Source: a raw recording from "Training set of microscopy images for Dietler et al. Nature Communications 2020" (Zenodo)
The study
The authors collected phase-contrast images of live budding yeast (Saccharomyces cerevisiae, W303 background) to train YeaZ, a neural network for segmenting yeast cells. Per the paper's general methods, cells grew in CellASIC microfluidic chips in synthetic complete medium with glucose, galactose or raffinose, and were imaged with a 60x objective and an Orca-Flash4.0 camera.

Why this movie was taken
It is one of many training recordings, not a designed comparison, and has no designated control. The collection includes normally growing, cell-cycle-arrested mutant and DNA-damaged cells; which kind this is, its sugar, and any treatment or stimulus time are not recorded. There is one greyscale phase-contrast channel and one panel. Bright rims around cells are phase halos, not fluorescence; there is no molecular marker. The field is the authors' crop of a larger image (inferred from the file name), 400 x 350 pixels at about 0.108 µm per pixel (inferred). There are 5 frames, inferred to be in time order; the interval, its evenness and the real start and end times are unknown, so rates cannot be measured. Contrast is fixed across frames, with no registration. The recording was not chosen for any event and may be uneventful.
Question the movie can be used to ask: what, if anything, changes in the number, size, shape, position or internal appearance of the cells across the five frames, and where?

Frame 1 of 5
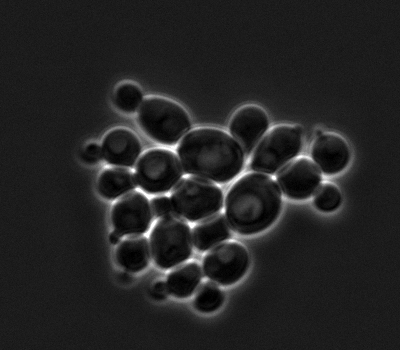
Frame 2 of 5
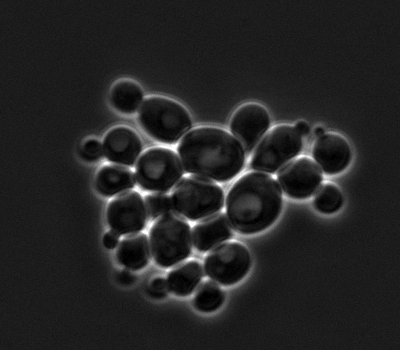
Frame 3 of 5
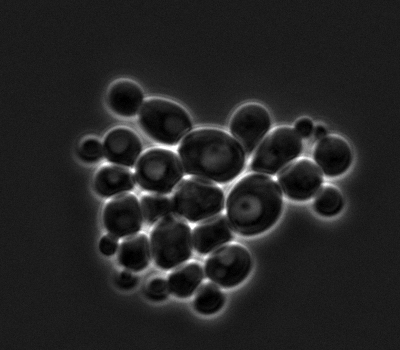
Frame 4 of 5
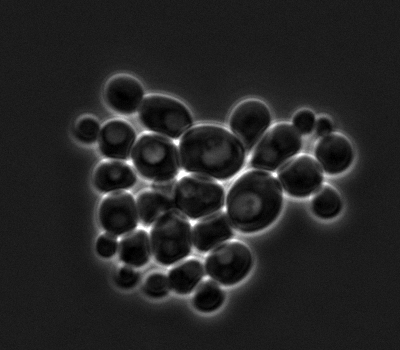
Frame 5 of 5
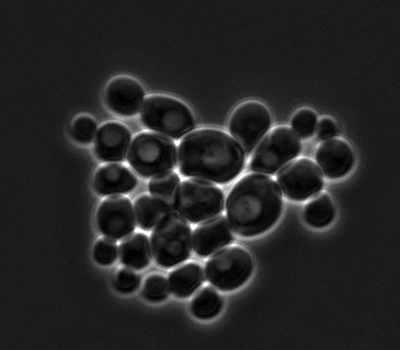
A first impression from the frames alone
A bud-sized body surfaces inside the packed layer and wedges it apart. Seen: no clear trace in frames 1-3, a faint overlapping body about 2 µm across in frame 4, and a distinct body of about 3 µm in frame 5. Visible buds gain only about 0.3-0.5 µm per frame, so it is unlikely to have emerged after frame 3. Inference: it probably grew above or below its neighbours, then entered the layer as its own expansion and the opening gap made room. If so, crowded colonies can store growth out of plane and release it sideways, which would also fool 2D counts and segmentation into scoring a birth.

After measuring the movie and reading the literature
Bud-like body appears in gap among packed yeast
In one crowded patch of yeast, a small body that is most likely a new bud appears in a gap as the cell above shifts about 1 µm and then 0.7 µm away, a kind of event already described for yeast.

The tests that would decide the mechanism, a z-stack and a wall or neck label, cannot be run on this single-plane recording, so depth, mother and cause are untested. The companion movie also did not repeat the abrupt displacement.

Budding yeast grow by adding small daughters, and in a packed patch a daughter must find room. The first reader's body is real. The gap beneath the pale-vacuoled cell holds a single bright halo line in frames 1-3 and two lines enclosing a body in frames 4 and 5, about 0.9 and then 1.7 µm apart at one column. Its half-level area rises from 87 to 288 pixels. Focus is stable.

The gap does open as the body appears. Among 14 cells whose outlines were followed, the pale cell hardly moves in frames 1-3, then shifts about 1.1 and 0.7 µm beyond the common drift (a check agrees, while poor-quality template matches in a check give less). But it is not alone: the upper-left cell jumps almost as far and the top-left cell shifts too, though its fit is unreliable. A local rearrangement that opened the gap is therefore a live rival. A longer interval is unlikely, since three of three well-contoured buds grow normally across that step.

The idea of growth stored out of plane and then released is not shown. The first reader argued the body is too big to have emerged after frame 3. In the companion movie, however, a bud goes from no trace to roughly 1.0-1.6 µm at a bright junction in one interval. Its neighbours also separate, but gradually and already before it is visible. The body's apparent growth in 4-5 is about twice that of visible buds, which could reflect occlusion in a two-dimensional projection. A dim notch in frames 2-3 looks like many ordinary contacts. Some out-of-focus growth is plausible, as another bud begins blurred and sharpens.

I found no report of this event in the source paper passages read. The kind of event is in print: the BABY paper (PMC10371227) says buds 'frequently first appear surrounded by cells, displacing their neighbours as they grow', describes a bud forming beneath the previous daughter, and says such buds can be missed in one focal plane. It also shows buds unannotated in YeaZ training images, covering the segmentation warning.

My reading is an ordinary bud expanding into a crowded junction (about 75%), perhaps briefly overlapped. Two of two newly appearing interior bodies came with separating neighbours; one of two came with an abrupt jump.

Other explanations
1. Bud emerging near the focal plane between frames 3 and 4, no stored growth (a variant of the best explanation): about 40%. For: the crop_2 bud does nearly this. Against: +0.93 µm equivalent diameter in 4-5, about twice visible buds; partial occlusion in frame 4 may inflate that.
2. The upper-left block (pale, upper-left, top-left cells) shifts for another reason, opening the gap and exposing a body already there: about 17%. For: 3 of 14 cells jump together, including ones not touching the body. Against: the body also grows and darkens in 4-5; the largest move is by the cell bordering it.
3. Free cell drifting in, or a lobe of the first interior body: about 5%. Against: the site is enclosed and a halo ridge separates the two.
4. Focus change, drift, uneven interval, or a projection/halo artefact: about 3% for the existence of the body. Against: focus stable, 10 of 14 cells nearly still, other buds grow normally. Single-plane projection could, however, have hidden an earlier body and distorts its apparent size and growth.

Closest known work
PMC10371227 (BABY, eLife 2023; passages opened). Same: 'Buds frequently first appear surrounded by cells, displacing their neighbours as they grow (Figure 1b)'; Fig. 1a caption: a mother can produce 'a bud beneath the previous daughter'; buds in a single Z section overlap neighbours, 'may even be missed entirely' and move more in Z. It cites Dietler 2020 among data showing overlap, and Fig. 3 supplement 3 shows buds unannotated in YeaZ bright-field training images. Left as new: only the abrupt neighbour shift in one event, which I did not find measured in the passages read.
PMC7665014 (YeaZ; passages opened): source; crowding and overlap only.
PMC11809470 (confined yeast, growth-induced pressure; not opened, abstract only): compressive stress; no single-bud entry in the abstract.

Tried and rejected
- Hidden bud in frames 2-3: the dim notch is within the range of ordinary contacts, so not used.
- Watershed contours failed for the first interior body, LL2 and the crop_2 bud in frame 3; ridge spacing was used for the last.
- 'Only one neighbour moves': rejected by the 14-cell outline fit.
- 'Abrupt displacement repeats in crop_2': rejected.
- Needed but not possible: z-stack, wall label, mother assignment, known frame interval.
- Searches for out-of-plane buckling or jamming in yeast gave nothing closer than BABY.

